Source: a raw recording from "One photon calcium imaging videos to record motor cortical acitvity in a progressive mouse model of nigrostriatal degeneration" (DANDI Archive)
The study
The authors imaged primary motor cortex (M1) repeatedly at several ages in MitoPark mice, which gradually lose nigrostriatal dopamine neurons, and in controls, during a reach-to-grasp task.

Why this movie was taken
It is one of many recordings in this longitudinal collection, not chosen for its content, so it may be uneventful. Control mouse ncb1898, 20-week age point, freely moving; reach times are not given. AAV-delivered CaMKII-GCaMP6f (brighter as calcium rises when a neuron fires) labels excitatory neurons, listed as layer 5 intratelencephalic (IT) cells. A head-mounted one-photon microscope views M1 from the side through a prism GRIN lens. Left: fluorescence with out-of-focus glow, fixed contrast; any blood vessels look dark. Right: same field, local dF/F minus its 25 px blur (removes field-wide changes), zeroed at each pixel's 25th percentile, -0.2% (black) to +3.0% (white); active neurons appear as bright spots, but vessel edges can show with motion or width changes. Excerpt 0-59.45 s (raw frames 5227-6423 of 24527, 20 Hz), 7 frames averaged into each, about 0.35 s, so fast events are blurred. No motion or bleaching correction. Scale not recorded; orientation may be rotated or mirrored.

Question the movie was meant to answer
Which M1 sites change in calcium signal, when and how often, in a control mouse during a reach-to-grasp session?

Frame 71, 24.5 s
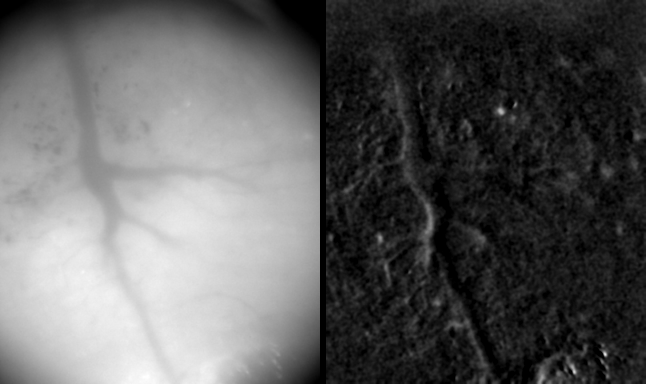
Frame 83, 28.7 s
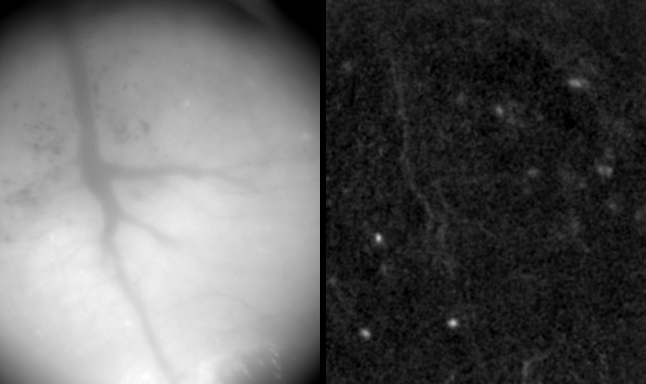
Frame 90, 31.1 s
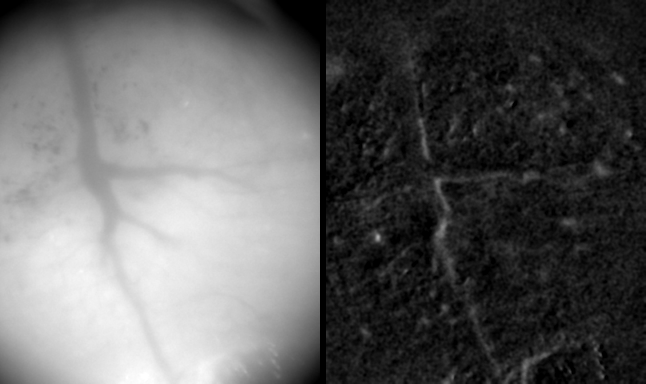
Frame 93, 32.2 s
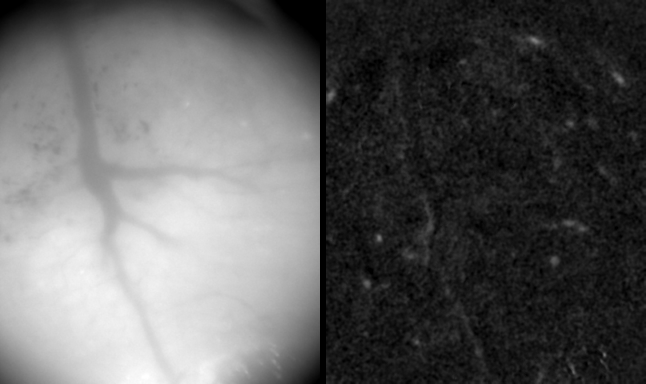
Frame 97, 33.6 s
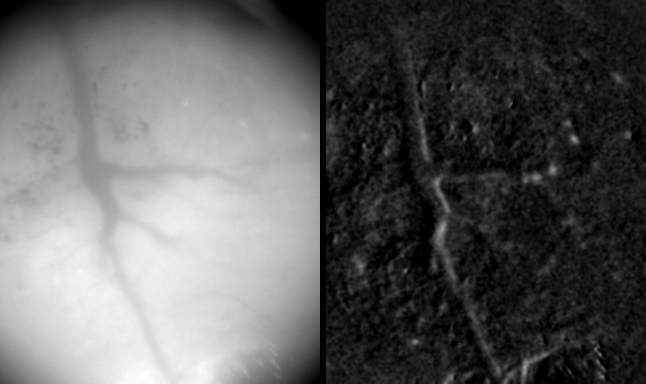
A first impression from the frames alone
A neuron drops below its own baseline for about six seconds, as if tonic firing paused. Seen: at 25.2, 26.9, 28.7, 30.4 and 31.1 s a compact, soma-sized dark spot sits where this cell is bright at 0-5, 42.3 and 55-58 s. It is still there at 28.7 and 30.4 s, when vessel relief is nearly absent, and it has no obvious bright partner, so displacement of a bright point explains it poorly. The notes tracked only its bright episodes. Inference: each pixel is zeroed at its 25th percentile, so a clear negative spot implies that this 'baseline' already contains activity. The cell may be weakly active for much of the minute and truly silent only here. Its signal would then be a pause as well as bursts, and its other dF/F values would be understated. The pause falls within the period when cells near the lower trunk are persistently active, so reciprocal recruitment or inhibition is possible from this single episode.

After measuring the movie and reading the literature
One motor-cortex cell falls quiet for six seconds
One spot the size of a brain cell in a mouse's motor cortex glowed above its lowest level for most of a minute and then stayed near that level for about six seconds, so the picture's "baseline" had been set while the spot was already partly bright.

Three tests this claim needs could not be run: the whole 24527-frame trace, alignment to reaches, and spike recording. A fourth, reciprocity with lower-trunk cells outside the episode, was run and came out against that reading.

What is seen is narrow but solid: 1 of 82 active sites, one episode. A soma-sized spot that is bright at the start, near 42 s and at 55-58 s becomes dark from about 25 to 31 s. In the registered left panel its excess over the surround is 1.23 +/- 0.13%, against a 25th percentile of 1.98% and a maximum of 5.05%. It is brighter in frames with the same displacement and in frames with the same surround brightness. None of 124 static bright points dips like this, and blur strong enough to explain the small loss of image texture barely changes the spot.

The first reader's point about the baseline holds. A quarter of frames must fall below a 25th-percentile zero in any trace, so darkness alone proves nothing; but this cell lies above its flat floor in 83-86% of frames. The result depends on threshold: at 4 noise SD the run shortens to 7 frames, below my criterion, and a 15th-percentile zero removes it at 3 SD. The 15-17 s period nearly reaches the same floor.

The raw processing matters. The 25th-percentile zero creates the sign of the dark spot, though not the change in brightness. Seven-frame averaging hides brief spikes and may merge bursts into a plateau. A 59-s excerpt can make a typical cell look persistently active, or a common low state look unique. One 8-bit step is 0.28% of the cell's level, but averaging over the soma makes the 0.7% drop measurable. The projection through out-of-focus light dilutes amplitudes and may mix cells.

Cause and mechanism are untested. Lower-trunk cells are anticorrelated over the whole clip (r -0.39) and before 21.7 s (-0.62), but without the episode r is -0.22, with 13 of 122 shifts as extreme, and after 33 s it is +0.19. Shared state remains possible.

Other movies gave no clean match by the strict rule; a looser rule finds 18 of 481 unvetted sites with sustained signal.

The nearest opened paper, PMC7815594, already describes sub-baseline GCaMP signals in tonically active neurons, and PMC4451462 shows suppressed layer 5B cells. What remains new is one more example.

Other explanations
1. Displacement or display only, about 3%: present in the registered left panel, no bright partner, matched-shift frames higher.
2. Surround brightening or blur subtraction, about 2%: five annuli agree; cell lower at matched surround.
3. Focus change, about 3%: texture did fall 2% in the floor, but simulated blur of that size barely changes the spot, and 0 of 124 static bright points dip.
4. Merged bursts rather than tonic firing, about 25% as a co-explanation: the fitted decay of about 2.2 s is slower than I expect of GCaMP6f (general knowledge), so activity probably tapered; spikes were not recorded.
5. Reciprocal recruitment or inhibition with lower-trunk cells, about 4%, lowered because its test failed. For: whole-clip mean r -0.39, 0 of 151 shifts as extreme; the most negative of all cells, -0.62, also beat all 151 shifts; 4 of 16 lower-trunk sites are elevated in the floor, against at most 3 in other windows; before 21.7 s r is -0.62, 0 of 46 shifts. Against: with 21.7-33 s removed r is -0.22 (13 of 122 shifts as extreme); after 33 s r is +0.19; only 5 of 16 sites have r below -0.3, and 11 of 65 sites elsewhere do. Slow traces leave few independent samples, so shift counts are optimistic.
6. Shared behavioural state, untested: 11 cells elevated at the floor, within the 0-12 range of other windows but in the top 9%.

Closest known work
Nearest: PMC7815594 (opened in passages): GCaMP falls below baseline when tonically active neurons are inhibited, and non-negative analyses miss it. Same principle; zebrafish and simulations, not mouse M1. What is left as new: only one further example, in one mouse M1 site, without spikes or behaviour.
PMC4451462 (opened in passages): awake-mouse M1 layer 5B, basal rate 5.7 Hz; 17 of 45 cells suppressed in movement (6.4 to 2.8 Hz). Same cortex; patch clamp with known behaviour, no calcium floor.
PMC13252005 (opened in passages): down-modulated M1 cells at grasps; +/-1 s window.
PMC12192352 (opened in passages): macaque SMA cells with increases or decreases, trial-aligned.
PMC6458908 (not opened, abstract): infraslow single-neuron firing in mouse prefrontal cortex.

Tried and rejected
Displacement, surround, annulus, focus (including simulated blur) and static bright points: rejected as main causes. Reciprocity with lower-trunk cells: not supported once the episode is removed. Uniqueness of sustained activity: rejected across movies by the looser rule (18 of 481 other sites, unvetted). Same cell at 18 weeks: no reliable match. Correction to my first version: I had said other windows reach 10-13 elevated cells; the 13 came from a window overlapping the floor. Non-overlapping windows reach 0-12.

